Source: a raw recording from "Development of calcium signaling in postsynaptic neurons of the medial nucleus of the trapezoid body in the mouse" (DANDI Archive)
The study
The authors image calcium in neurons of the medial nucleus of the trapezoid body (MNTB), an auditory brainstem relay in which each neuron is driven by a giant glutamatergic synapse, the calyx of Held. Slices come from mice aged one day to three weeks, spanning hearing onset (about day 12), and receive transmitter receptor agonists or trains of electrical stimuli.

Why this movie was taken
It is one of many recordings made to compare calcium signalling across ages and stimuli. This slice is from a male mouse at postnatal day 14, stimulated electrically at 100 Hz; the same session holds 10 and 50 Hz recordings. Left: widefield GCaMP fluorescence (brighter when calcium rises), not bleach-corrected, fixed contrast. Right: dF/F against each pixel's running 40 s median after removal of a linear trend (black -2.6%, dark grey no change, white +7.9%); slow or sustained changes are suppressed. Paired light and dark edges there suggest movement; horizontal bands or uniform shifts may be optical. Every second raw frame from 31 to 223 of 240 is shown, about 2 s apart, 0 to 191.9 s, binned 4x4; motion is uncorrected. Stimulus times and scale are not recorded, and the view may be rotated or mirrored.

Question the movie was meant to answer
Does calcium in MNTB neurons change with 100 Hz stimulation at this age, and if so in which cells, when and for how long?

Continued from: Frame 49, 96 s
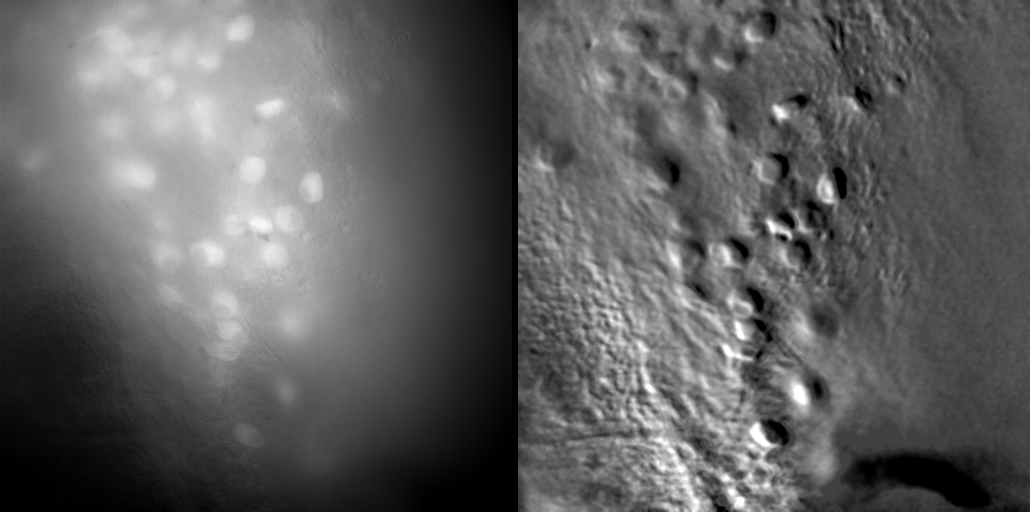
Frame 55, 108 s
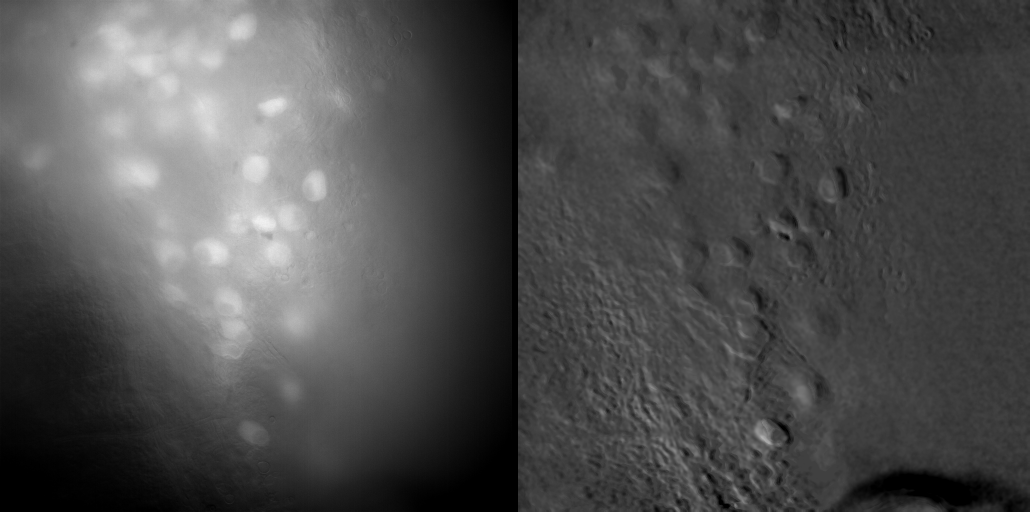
The tip soma goes on loading after the slice has turned back, which separates its signal from the movement. From 96 to 104 s it brightens to about 70% above its 90 s level over the neuropil, then holds to 108 s, while the tissue recoils through nearly half of its slip. Its cytoplasm stays clearly brighter than its nucleus. Sustained entry or store release could make a calcium rise this slow, for instance through metabotropic receptors, though that is a guess. The cell's fitted length shrinks by about a tenth, so sharper focus may add to the rise, but its integrated fluorescence also grows by about half, which refocusing alone should not do.

The blurred lower soma has instead lost about a third of its gain by 108 s, roughly in step with the recoil. Calcium clearance and returning focus predict the same fall there, so its response is less certain. A few blurred upper somata gain another 1 to 2% slowly. Neuropil brightness has halved by 98 s and continues down; fibres clearing calcium could do this, but so could the optical return of the tissue. The somata near the lower tip again move nearly twice as far as the uppermost ones.

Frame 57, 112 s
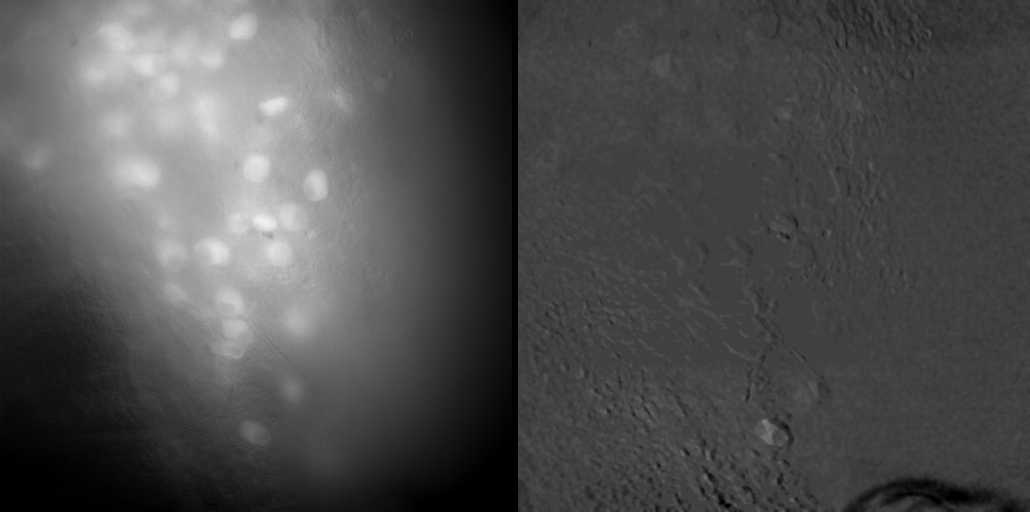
The tip soma stays loaded and has only begun to decline. Over these 4 s it loses only a small part of its peak, much more slowly than the rim pairs on other somata fade as the slice settles. Its uneven interior reflects bright cytoplasm around a darker nucleus, and the remaining dark rim reflects displacement. Slow calcium clearance, or continued release against it, fits the cell better than the recoil does. At 112 s the tissue lies level with its sideways position at 92 s, yet the soma is considerably brighter. The blurred lower soma fades further, and for that cell a change of focus explains the fall as well as clearance does.

Most other bodies match their medians. That match does not prove constant calcium, because a median follows a steady drift, but followed through the movement the central somata show no step.

At 110 s, outer neurons and cell-free tissue again darken together behind straight boundaries and recover by 112 s. This repeat of the 56 s dip strengthens its illumination or readout origin, and the central somata show no abrupt accompanying response.

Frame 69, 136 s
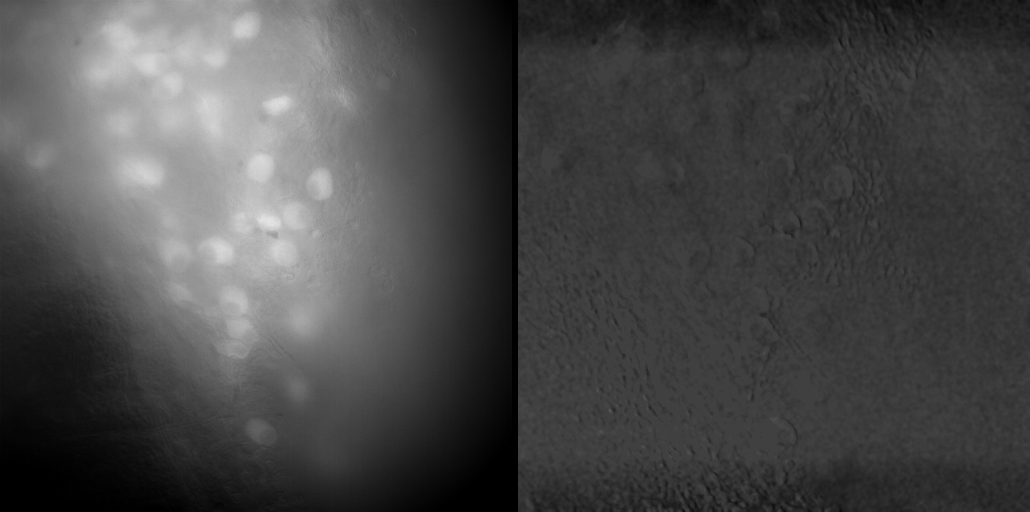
The tip soma clears slowly and incompletely. By 136 s it has lost roughly a third of its gain and is still about 45% brighter above the neuropil than at 90 s, even though its light interior vanishes from dF/F by about 124 s; the running median has risen to meet it. Calcium pumps working against lingering entry or release could give such a tail, although focus may have settled differently as well. The blurred lower soma is back near its 90 s level, as either clearance or refocusing would leave it.

The slice keeps sliding the same way, the tip still moving nearly twice as far as the top. By 136 s the uppermost somata lie beyond their position before the lurch while the tip has yet to reach it, so elastic recoil alone cannot explain the motion and a steady drift has joined it.

At 132 and 136 s a sharp soma at the nucleus's flank stands out whole, slightly lighter than its surroundings. Its fluorescence is falling against the neuropil throughout, so this is median pinning rather than calcium entry. No further neuron shows an abrupt rise.

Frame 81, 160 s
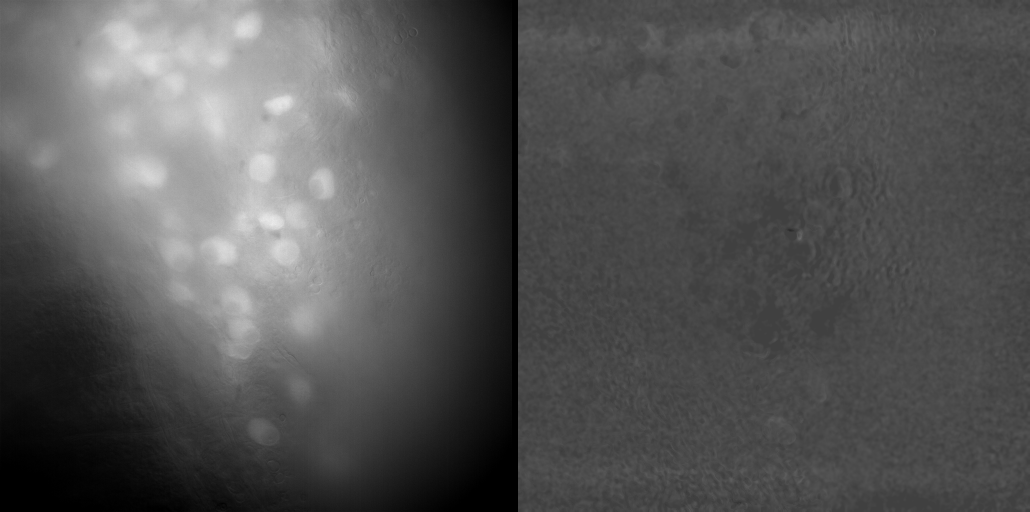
No further MNTB neuron loads calcium abruptly; the slice's slow drift explains most of what changes. The tip soma keeps a steady surplus, still over 40% brighter above the neuropil than before the lurch, so its decay has stalled. Persisting calcium is possible, but at this stage a lasting focus difference explains it as well.

From 144 to 152 s, neuropil and one flank of many somata sink below their medians while the cell bodies shift slightly away from those dark flanks. A true fall in calcium should dim whole cells rather than mark the same side of each. The flank soma that stood out whole at 136 s also darkens along that side and by 160 s is little more than an outline, as displacement predicts.

At 156 s the nucleus is almost featureless, probably because the steady drift pins pixels to their medians, so this is not proof of resting calcium. By 160 s somata, neuropil and nearly cell-free tissue lighten together, which suggests an optical or baseline change rather than network activity. Blurred patches around the lower somata stay at their medians; pinning could do that, so reduced calcium entry or inhibition need not be involved.

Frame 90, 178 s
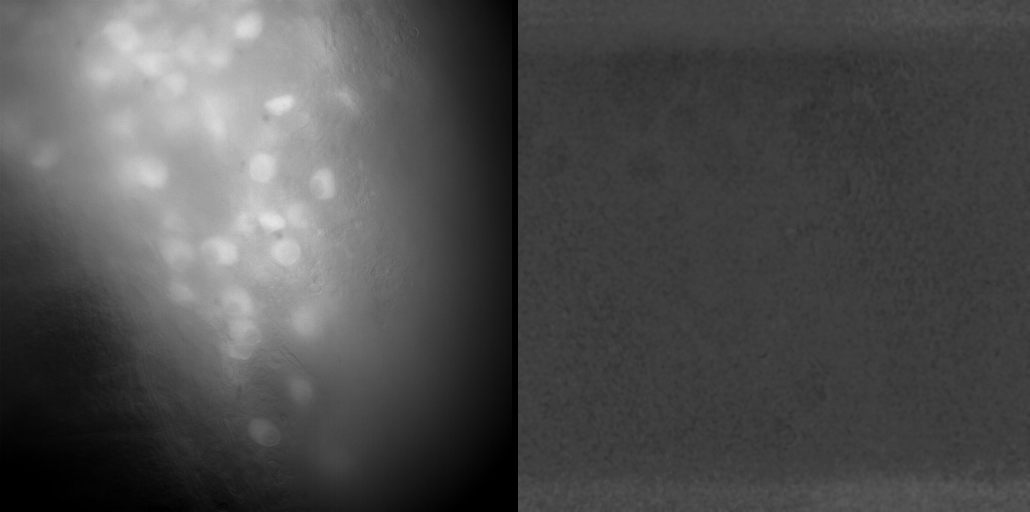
The MNTB neurons show no further abrupt calcium rise; what changes looks like the slice and the optical baseline. From 164 to 172 s the field sits modestly above its median, but nearly cell-free tissue lightens as much as neuropil, while several somata stay darker than their surroundings. Active principal cells should do the reverse, with calcium loading the soma most clearly. Nor does the relative dimming require inhibition, because many somata carry a dark flank and a lighter opposite one on the same sides, as expected from a small shared displacement. The patches I noted around the lower somata at 160 s resolve partly into these flanks, so movement contributes there as well as pinning.

By 176 s the lightening and most of the paired rims have gone together, and by 178 s the nucleus is nearly featureless. Clearance from separate neurons would hardly be so uniform; renewed tissue movement or the median catching up is likelier, and either could hide small or slow calcium changes.

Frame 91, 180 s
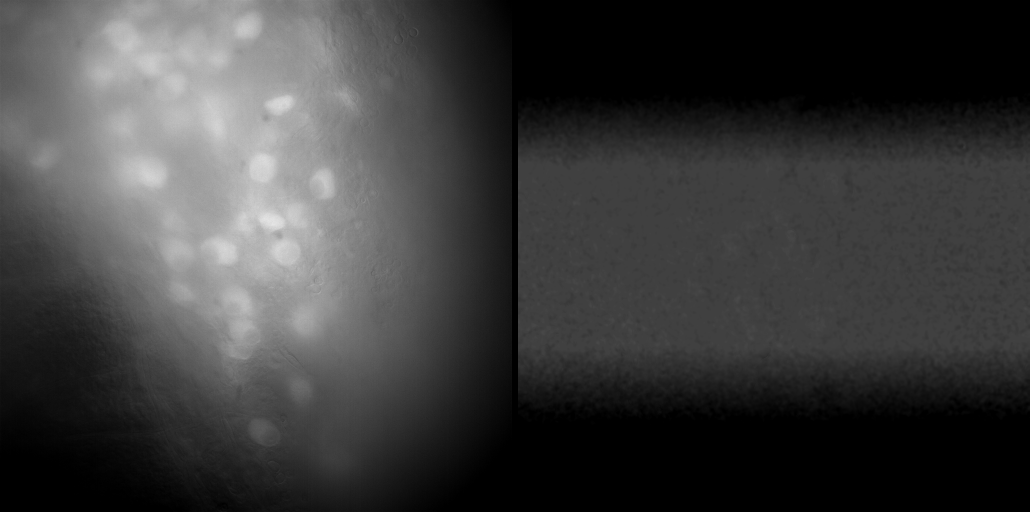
The MNTB neurons show no calcium response in this 2 s step. In the readable middle of the nucleus, the somata stay level with the neuropil and nearly cell-free tissue, with no whole cell brightening as a 100 Hz calyceal train might make it do. This is weak evidence against drive, because pixels pinned to their medians could hide a small rise.

The upper neurons and those at the lower tip dim together with tissue that has almost no cells, while their outlines and positions barely change. Calcium extrusion or inhibition would follow cells or their inputs, not straight boundaries across the whole field. This third dip, after those at 56 and 110 s, is therefore almost certainly from illumination or readout. It hides any small response in the outer neurons, and it cannot be taken as a stimulus marker.

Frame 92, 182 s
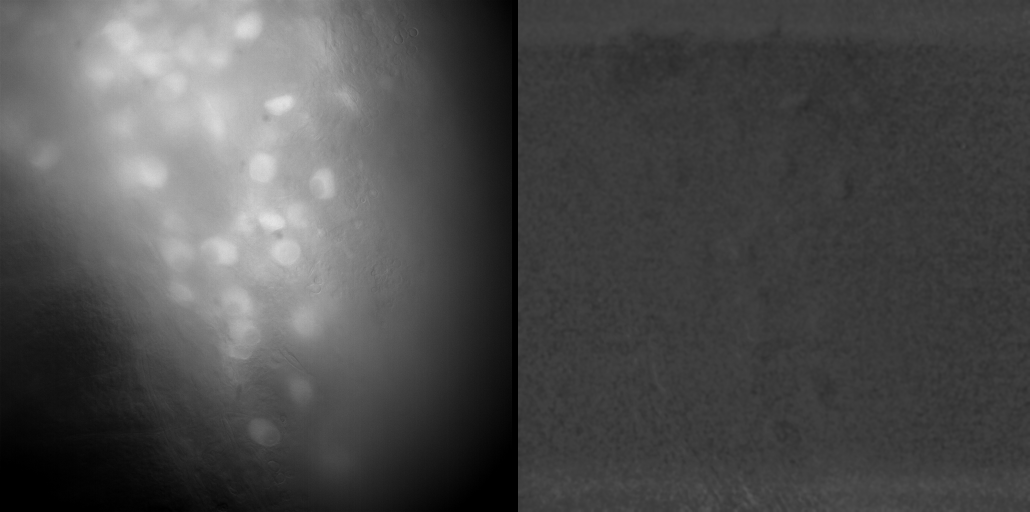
The upper and lower-tip MNTB neurons emerge from the dip with no new calcium load. They return close to their medians together with nearly cell-free tissue in one 2 s step, as before at 58 and 112 s, so the recovery is optical rather than calcium refilling. A small, brief rise hidden at 180 s could already have been cleared, but a large, lingering build-up from a 100 Hz train should have left whole somata light, and none are.

What cell-related contrast remains is negative and barely above the noise. The blurred soma near the lower tip, the tip soma's outline and patches over the blurred upper neurons sit slightly below their medians. Lower calcium is possible, but these are mostly out-of-focus cells in a slice that has been drifting, so a small focus change or a lagging median is likelier. There is no reason to invoke inhibition.

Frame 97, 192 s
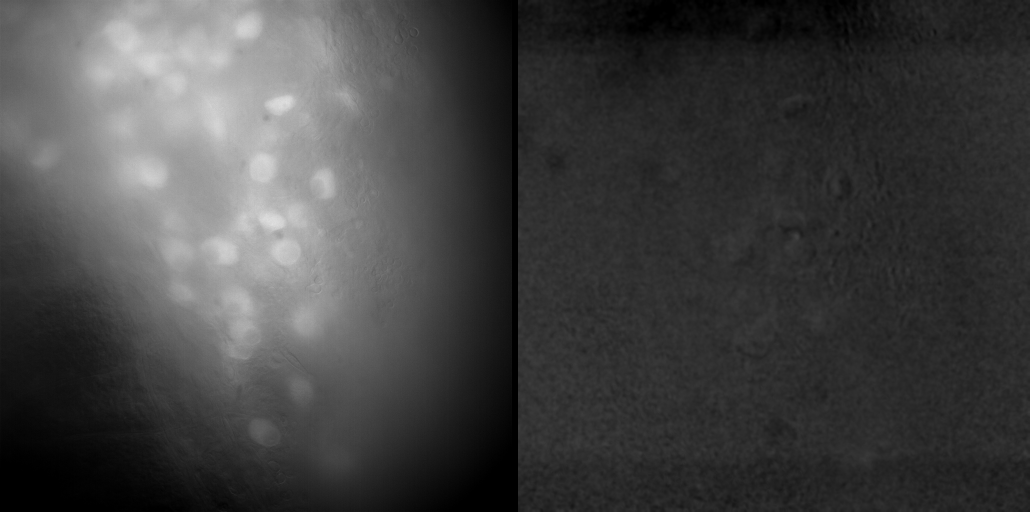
The MNTB neurons end the displayed record without another abrupt calcium rise. The tip soma remains about 40% brighter above the neuropil than before the lurch, though its outline is now wider, so focus may account for much of this residue; its blurred neighbour is close to its 90 s level.

After 184 s, neuropil, somata and nearly cell-free tissue sink together below their medians. From 186 s, fibre texture sharpens beside the nucleus, and by 190 s paired rims mark the flank soma and several central somata. A very small displacement, a focus change or slow dimming explains this better than calcium extrusion. The blurred cells around the lower central somata look slightly lighter than nearby tissue at 192 s, but remain at or below their medians.

Two blurred somata on the opposite side darken as whole spots from about 188 s. Lower calcium is possible, but defocus is likelier. The outer bands alternate nearly every displayed frame, confirming an optical origin.

The tip soma is therefore the one probable responder, with its neighbour a weaker candidate. The silence of the other neurons could reflect cut axons, responses too small to see, or weak calcium entry per spike at P14.

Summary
Each MNTB principal neuron is driven by one calyx of Held, whose glutamate normally fires it nearly spike for spike. Calcium enters through glutamate receptors and voltage-gated channels or leaves stores, and buffers and pumps clear it. A 100 Hz train raises somatic calcium visibly only if entry outpaces clearance.

For 90 s no neuron showed an abrupt rise. Three blurred neurons gained 3 to 6% on the neuropil over the first 30 to 40 s and one upper soma gained 3% around 42 s, all too slowly to look driven. Between 90 and 94 s the slice lurched, about half a cell length at the lower tip and half that at the top. In the same step two lower neurons brightened abruptly as whole cells. The tip soma climbed until 104 s, to about 70% above its earlier level over the neuropil, mainly in its cytoplasm, while the tissue was already recoiling. It then declined slowly and incompletely. Its blurred neighbour peaked at 94 s, over a third up, and was back by about 136 s. Neuropil brightened by about 3% and lost half of this by 98 s. The slice drifted on past its starting place, with no second response.

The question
Calcium probably does change, in few cells. The tip soma is the best responder: onset between 90 and 92 s, peak near 104 s, still elevated at 136 s. The blurred neighbour is a weaker candidate because its time course resembles the recoil, and a few blurred upper somata rose by only 1 to 2%. The sharp central somata showed no whole-cell rise.

Stimulus times are not stored, but recordings of the same series and frame range, one from the same animal and others at P7 and P21, also show cells brightening between 90 and 98 s. The train was therefore probably given at about 90 s. That remains an inference, and the coincident lurch means focus may exaggerate the sizes. Small responses, slow accumulation and events hidden by the outer dips (56, 110, 180 s) remain possible. Cut axons could explain the silent cells as well as weak entry per spike.

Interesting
1. The tip soma kept brightening for about 10 s while the tissue moved back (92 to 104 s). I am moderately confident that this is calcium: its cytoplasm brightened more than its nucleus and its total fluorescence rose by about half. Prolonged store release or a long train could explain the slow climb. Repeat with a calcium-insensitive red label, logged stimulus times and metabotropic and ionotropic blockers.

2. Three blurred neurons (0 to 40 s) and one upper soma (36 to 50 s) brightened slowly and kept the gain for tens of seconds. Spontaneous calcium accumulation is possible, but refocusing is likelier; confidence in calcium is low. Ratiometric or volume imaging would separate them.

3. The lurch coincided with the neuronal rise, and the other slice from the same animal lurched at the same time. Stimulation, or whatever accompanied it, may move the tissue; I am confident of the motion, not its cause. Test trains with synaptic transmission or sodium channels blocked, and sham trials with the electrode in place.

